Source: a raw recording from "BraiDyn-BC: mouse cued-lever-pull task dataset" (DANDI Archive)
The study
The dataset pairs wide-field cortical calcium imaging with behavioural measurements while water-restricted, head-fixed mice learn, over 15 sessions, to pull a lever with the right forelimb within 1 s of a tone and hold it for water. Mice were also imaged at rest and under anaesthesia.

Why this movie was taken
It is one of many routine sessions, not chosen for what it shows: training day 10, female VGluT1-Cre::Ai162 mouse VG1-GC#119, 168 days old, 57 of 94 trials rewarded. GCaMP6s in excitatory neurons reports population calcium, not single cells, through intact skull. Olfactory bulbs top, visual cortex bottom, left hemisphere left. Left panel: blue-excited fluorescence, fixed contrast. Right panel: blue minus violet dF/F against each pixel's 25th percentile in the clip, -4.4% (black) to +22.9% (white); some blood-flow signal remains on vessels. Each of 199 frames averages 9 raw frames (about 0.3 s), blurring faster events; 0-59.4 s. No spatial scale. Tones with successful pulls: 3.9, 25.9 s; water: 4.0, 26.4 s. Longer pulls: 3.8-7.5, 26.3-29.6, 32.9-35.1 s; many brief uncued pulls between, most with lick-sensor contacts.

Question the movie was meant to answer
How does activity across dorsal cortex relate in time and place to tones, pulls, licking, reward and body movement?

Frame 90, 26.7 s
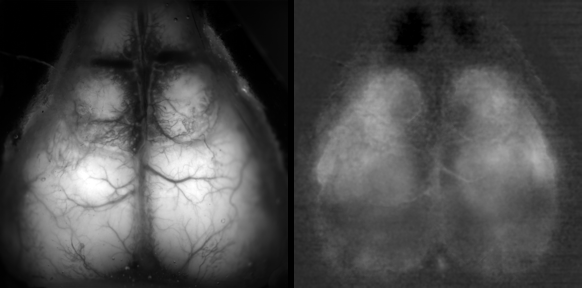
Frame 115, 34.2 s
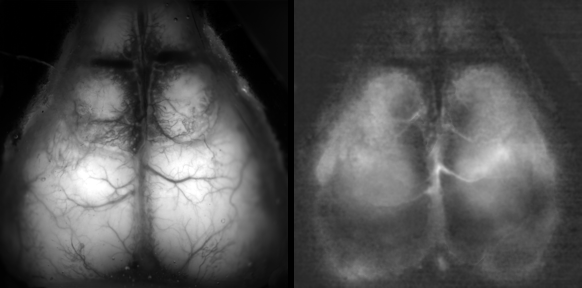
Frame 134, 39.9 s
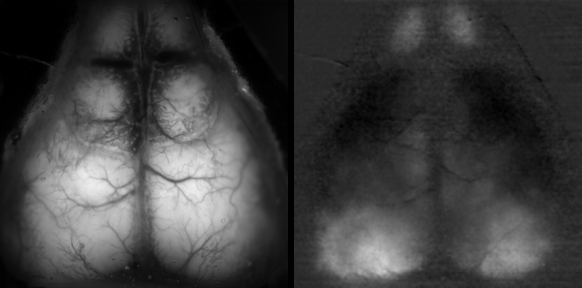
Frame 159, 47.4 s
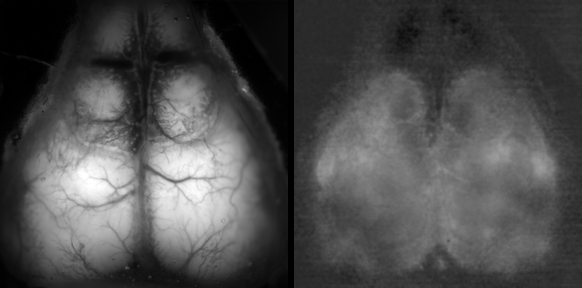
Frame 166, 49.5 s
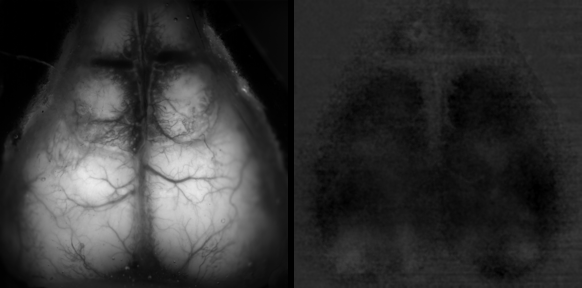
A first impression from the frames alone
Limb patches are selectively depressed on both sides just before pulls, while midline and posterior areas rise. At 25.2, 45.6 and 57.6 s the future centres of the bout are the darkest cortical patches, compact and bilateral, while neighbouring or posterior cortex is near or above baseline. The notes report the same order near 50.1 and 53.1 s. The areas that later become strongest are thus lowest beforehand. Possible causes are preparatory sensory gating, stillness removing limb input, or delayed blood absorption focused where the last bout was strongest. The last is a serious rival because these sites were highly active about 2-3 s earlier.

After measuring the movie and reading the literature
Limb patches fall dark between lever pulls
Between lever pulls, a small spot on each side of the mouse's brain surface, probably the hindlimb touch area, often falls below its surroundings, but the same spots also go dark in a resting mouse that is not pulling, and time since the last pull and blood-flow signals explain enough of it that a special preparation for the pull is not shown.

The tests that pull specificity needs come first. Task gaps that do not end in a pull hardly exist here, limb video is absent, and the resting control is one clip of one mouse. Where I could test, results are mixed, so a preparatory cause is not shown.

What is seen: between pulls, two compact patches, one per hemisphere, stand out as dark. At 25.5 s they are 4.9 points of dF/F below their ring, before the tone; like moments occur near 46, 50.1 and 57.9 s. Their place suits hindlimb somatosensory cortex (inference). They lie below the ring before 9 of 13 main-clip pulls and 42 of 52 pulls over five task movies from four mice, also in blue light alone. They are the lowest of five sites before only 6 of 13 pulls; retrosplenial cortex rises before 10 of 13, medial frontal and visual cortex before 7 each. Bouts peak elsewhere, about 28 px away.

Is the patch specifically pushed down before a pull? Contrast falls in every one of 13 main gaps, but decay after the last bout does much of this. Keeping only frames 2 s or more after it leaves 3 of 4 falling, and 1 of 4 in blue; over task movies 20 of 27, and 14 of 27 in blue. Violet contrast rises in 10 of 10 main gaps at the 1.5 s rule, so blood-flow recovery builds part of the slope. Only other3 keeps a significant late fall (7 of 7), and there the surround rises.

Is it stillness? The resting mouse shows dark patches in 33 of 33 frames at 2-12 s and 11 of 11 at 14-17.4 s with no pull. But later, again mostly still, they are bright in 28 of 30 frames (48-57 s), and the violet signal explains most of that reversal. Still, pull-free bins are negative in 2 of 6 in the main clip and 0 of 3 in other6. So stillness is not sufficient. Loss of limb drive after movement, with slow recovery of blood signal, is the best-supported account, at about 0.55, not proven.

Striking frames such as 25.5 s add a second element: surround flares in which the patch does not join. Of four main flares, all precede a pull within 1 s, but only two spare the patch; in task movies 14 of 37 do, at rest none of 9.

The baseline choice, unscaled violet subtraction, 0.3 s averaging and the minute-long excerpt can produce the sign and part of the depth, but not alone the paired shape or the abrupt blue drop.

Mice making self-initiated pulls are known to show motor-cortex inhibition and informative limb cortex seconds beforehand (PMC9671502). What is left as new is spatial detail.

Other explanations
1. Preparatory inhibition or gating (about 0.17). For: with the 2 s rule contrast still falls in 20 of 27 task gaps against 1 of 4 at rest; significant only in other3 (7 of 7, p 0.016), where the surround rises (6 of 7) and the patch does not fall (3 of 7); regression leaves an extra -0.9, -0.8, -1.8, -1.1 points in main, other6, other2, other3 but -0.2 in other5 and +0.6 at rest. Against: blue alone falls in 14 of 27; main blue 1 of 4; dark patches without any pull at rest; dips 2.8-5.3 s before the next pull in other3 and other5. Needed and not possible here: task gaps not ending in a pull, limb video.

2. Blood-flow residue as the main cause (about 0.22, raised). For: violet contrast rises through the gap in 10 of 10 main and 11 of 11 other6 gaps (1.5 s rule), which makes corrected contrast fall; violet supplies about 0.7, 1.3, 1.6 points of pre-pull contrast in main, other2, other5 and most of the resting contrast. Against: blue alone is negative before 42 of 52 task pulls; violet is about zero in other6 and other3 pre-pull levels; contrast drops 2.7 points in one 0.3 s frame at 25.5 s. Violet was reconstructed by me from the two panels, so is approximate; hemoglobin was not measured.

3. Surround flare sparing the patch. In main 4 flares (ring up 1.5 points or more per frame, over 1 s after a pull) all preceded a pull within 1 s, but the patch rose less than half as much in only 2 of 4, and more than the ring in 1. Task movies: 14 of 37 spared, 18 of 37 followed by a pull within 1 s; rest 0 of 9 spared. So it explains single striking frames (25.5, 50.1 s), not the pattern in general.

4. Motion, display or vessels (below 0.05): bilateral, four mice with different vessels, also in blue.

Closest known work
Nearest: PMC9671502 (opened, passages), wide-field calcium before self-initiated lever pulls in mice. Same: negative phase in motor cortex from about 5 s before pulls, limb somatosensory cortex most informative, body movement reduced, warning that repeated recent pulls impose oscillations. Differs: one wavelength without haemodynamic correction; regional averages. Left as new: only the spatial detail, a compact bilateral patch contrasted with its ring, its presence in a resting clip, and the violet contribution.
PMC8285666 (opened, passages): transient orofacial sensorimotor suppression while withholding licking, causal. Differs: cue-evoked, not limb.
PMC12307678 (source; opened, passages): above.
Not opened: PMC5883328 (arousal effects differ by modality) and PMC3220684 (default-mode-like network in rodents).

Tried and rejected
My first reading that the patch itself does not change late in the gap in the main clip came from pooled frames (-1.72 to -1.87%). Paired by gap the patch falls in 12 of 13; once frames within 1.5 s of the last pull are removed, 7 of 10, p 0.13. I therefore dropped 'mostly the surround rising' and 'mostly stillness'.
Forelimb site as the single depressed site: at 25.5 and 50.1 s it is about 0%, though it also falls before 12 of 13 pulls with no allowance for decay. Future bout centre = darkest point: rejected. Circular-shift p values only show that pre-pull frames differ from a clip including bouts; not counted.
Could the processing have produced it? The 25th-percentile baseline makes zero arbitrary and depends on how much of a clip is movement; unscaled violet subtraction adds to the depth and slope; nine-frame averaging blurs onset, and forepaws move before lever onset, so late frames may include movement. These can create negative sign and depth, but not alone the bilateral shape or one-frame drop in blue. Each clip is 59.4 s of a 30-min session: 8-13 gaps each, frames autocorrelated.
Literature searches found no published map of dark hindlimb patches in stillness; the search is limited to open titles and abstracts.

